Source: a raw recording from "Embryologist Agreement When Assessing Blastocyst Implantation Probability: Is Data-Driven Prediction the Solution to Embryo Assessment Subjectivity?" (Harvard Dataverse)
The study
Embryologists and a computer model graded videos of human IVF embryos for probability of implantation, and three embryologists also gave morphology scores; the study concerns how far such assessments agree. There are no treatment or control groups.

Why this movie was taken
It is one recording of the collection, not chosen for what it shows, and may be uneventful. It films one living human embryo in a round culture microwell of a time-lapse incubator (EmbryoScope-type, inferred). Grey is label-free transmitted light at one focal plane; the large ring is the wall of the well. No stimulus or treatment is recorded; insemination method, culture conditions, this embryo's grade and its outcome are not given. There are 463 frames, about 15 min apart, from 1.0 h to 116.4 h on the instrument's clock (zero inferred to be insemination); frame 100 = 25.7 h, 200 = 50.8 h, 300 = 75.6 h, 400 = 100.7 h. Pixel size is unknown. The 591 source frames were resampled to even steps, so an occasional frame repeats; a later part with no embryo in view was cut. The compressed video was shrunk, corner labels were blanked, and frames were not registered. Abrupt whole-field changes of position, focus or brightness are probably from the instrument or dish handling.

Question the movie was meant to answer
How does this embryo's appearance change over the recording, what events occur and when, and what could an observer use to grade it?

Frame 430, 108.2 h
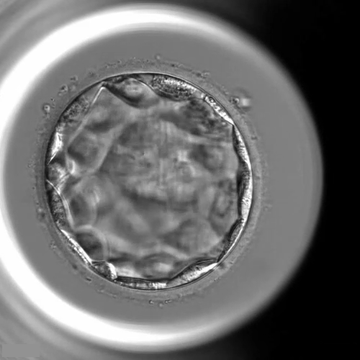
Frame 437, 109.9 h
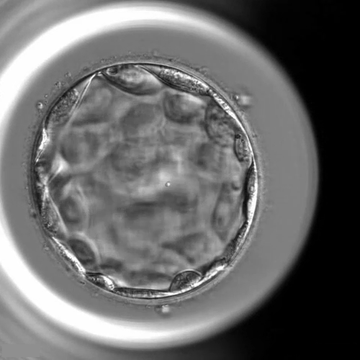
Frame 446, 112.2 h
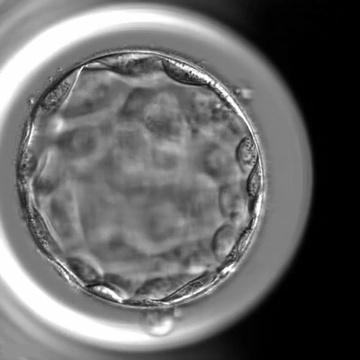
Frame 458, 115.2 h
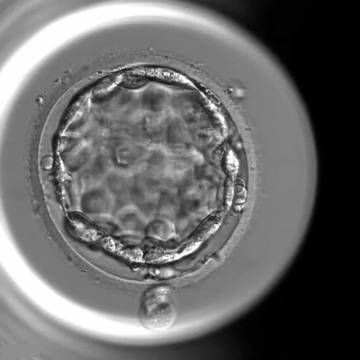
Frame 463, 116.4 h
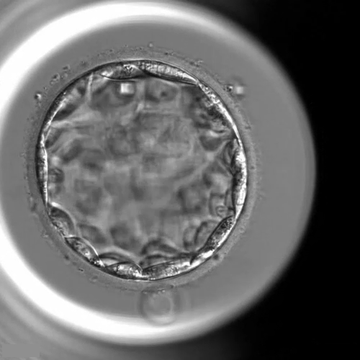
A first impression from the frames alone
The zona keeps much of its stretch when the blastocyst lets go of it. Seen: after collapse the inner zona face stands clear of the embryo on the left and below, yet it remains far wider than in the cleavage-stage embryo. Rough contact-sheet estimates are about 175 units across at the start, 245 at 112.9 h and 220 at 115.2 h, so less than half of the added width had recoiled in the first half hour. This qualifies Note 19, which stressed elastic recoil. Inference: the shell may be viscoelastic, permanently stretched or softened by proteases; slow continuing recoil may have been cut short by refilling.

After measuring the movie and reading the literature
Embryo's shell stays stretched after the embryo collapses
In both of the two human IVF embryos that deflated fully while we could see their shells, the shell shrank partly and slowly, and it was still clearly wider than before the embryo swelled when the refilling embryo pressed on it again, so we cannot tell whether the stretch is permanent.

What cannot be tested comes first: no shell here stays unloaded for longer than about an hour, so permanent stretch is not shown, and nothing reports enzymes.

A human blastocyst swells inside its zona pellucida, thinning this shell, and sometimes deflates within minutes. The shell is then suddenly unloaded. The first reader claimed that it stays much wider than in the cleaving embryo. Tracing confirms this in 2 of 2 large collapses.

In ISLI_394 the inner face measured about 171 px across before expansion (frames 330, 353), 240-248 px at full expansion and 245 px just before collapse. It was 227 px in the first collapsed frame (456), then 219, 215 and 212 px over an hour. Thus about 27% of the added width had recoiled when first seen, 43% half an hour later and at most 47% after an hour. Fixed particles on the outer zona agree in direction, 1.00 to 1.21 to 1.10, though they give a slightly larger recovery of 54%. The well radius is stable to about 2% in the frames where it could be fitted, no frames repeat, and an automatic edge finder lies within 1.5 px of the hand traces. The collapse lies between frames 455 and 456; the frames given began earlier. Much of the shell stood clear of the embryo, although contact above or below the focal plane is unseen.

EQWJ_737 collapsed from about 1.8 times its resting radius, and its torn zona stayed about 1.5 times rest, 34-38% recovered over 45 min. Its free wall was still shrinking at the last frame measured. Two other embryos offered no test.

ISLI_394's shrinkage decelerates; four points fit a time constant near 20 min and a plateau 1.24 times rest. But the last point is partly in contact with the refilling embryo, and EQWJ_737 shows no plateau. The shell also thickens as it shrinks, so some thinning was reversible. After a smaller earlier collapse thickness was near rest, while width was still 1.06 times rest with the embryo in contact.

The best reading, about 65%, is time-dependent recoil with a residual stretch lasting at least 45-60 min. Slow complete recoil, partial enzymatic softening, and hidden contact remain open. Apparent shell volume stayed at 0.7-0.8 of rest, which a label-free single plane cannot assign to lost water or lost material.

The dataset record does not address this; the source article was not found. The nearest opened work shows viscoelasticity, hysteresis and fluid loss of the zona in compressed oocytes (PMC7979617). What remains new in ten searches is the measured recoil after natural collapse in two embryos: a new case of a known property.

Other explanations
1. Slow but eventually complete recoil, cut short by refilling. For: still shrinking in both embryos, clearly so in EQWJ_737. Against: deceleration in ISLI_394. This is the same class of material behaviour without permanent set; cannot be excluded. About 50% that no permanent set exists.
2. Enzymatic softening or loss of zona material. For: apparent shell volume 0.7-0.8 of rest after the late collapse versus ~1.05 after the early one. Against: it rose from 0.69 to 0.80 during recoil, which suggests water returning; no enzyme readout and fuzzy outer edge. About 30% as a contributor.
3. Unseen contact or trapped fluid holding it open. For: single focal plane, upper contact in all collapse frames. Against: free walls are shrinking, and EQWJ's shell is torn. About 10-15%.
4. Magnification, focus, tracing or resampling artefact. Against: particles, automatic edges, well radius and no repeated frames. <5%.

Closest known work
Nearest: PMC7979617 (opened, passages): visco- and poroelastic zona in compressed and indented oocytes; force relaxation, closed hysteresis loops, zona volume loss by fluid flow and partial volume recovery. Same: time-dependent, compressible zona. Differs: oocytes, external loading over minutes, no residual diameter after natural blastocyst collapse. What is left as new is only the measured recoil in two living embryos.
PMC11595650 (opened, passages): AI measurement of human blastocyst area and zona thinning during expansion; no zona size after collapse in the passages read.
PMC12985992 (opened, passages; no match for collapse, elastic, recoil, stretch): zona thinning to 120 h.
PMC6993169 (opened, passages): human blastocyst collapse scored by embryo volume and pregnancy; no zona recoil in passages read.
PMC10136587, PMC9319074, PMC7443135 (not opened; abstract openings only): oocyte zona viscoelastic or hyperelastic properties.

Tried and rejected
Outer zona edge as main measure: too fuzzy, replaced by fixed particles. Shell volume at 449: inner face and trophectoderm not separable. Automatic marker picks b282 and b122 at 456 were mislocated; the four-marker set uses hand readings without them. Frame 463 not used as recoil, since the embryo touches the shell. Well fits at ISLI 449 and 455 and EQWJ 444-448 failed or are doubtful because the embryo overlaps the edge, so EQWJ magnification was not independently checked at collapse. The 24-angle hand trace made EQWJ look nearly arrested; the automatic trace contradicted this and the claim was withdrawn. Recoil at 416 not used as evidence of different elasticity. EQWJ particle chord dropped: the torn shell changed shape.

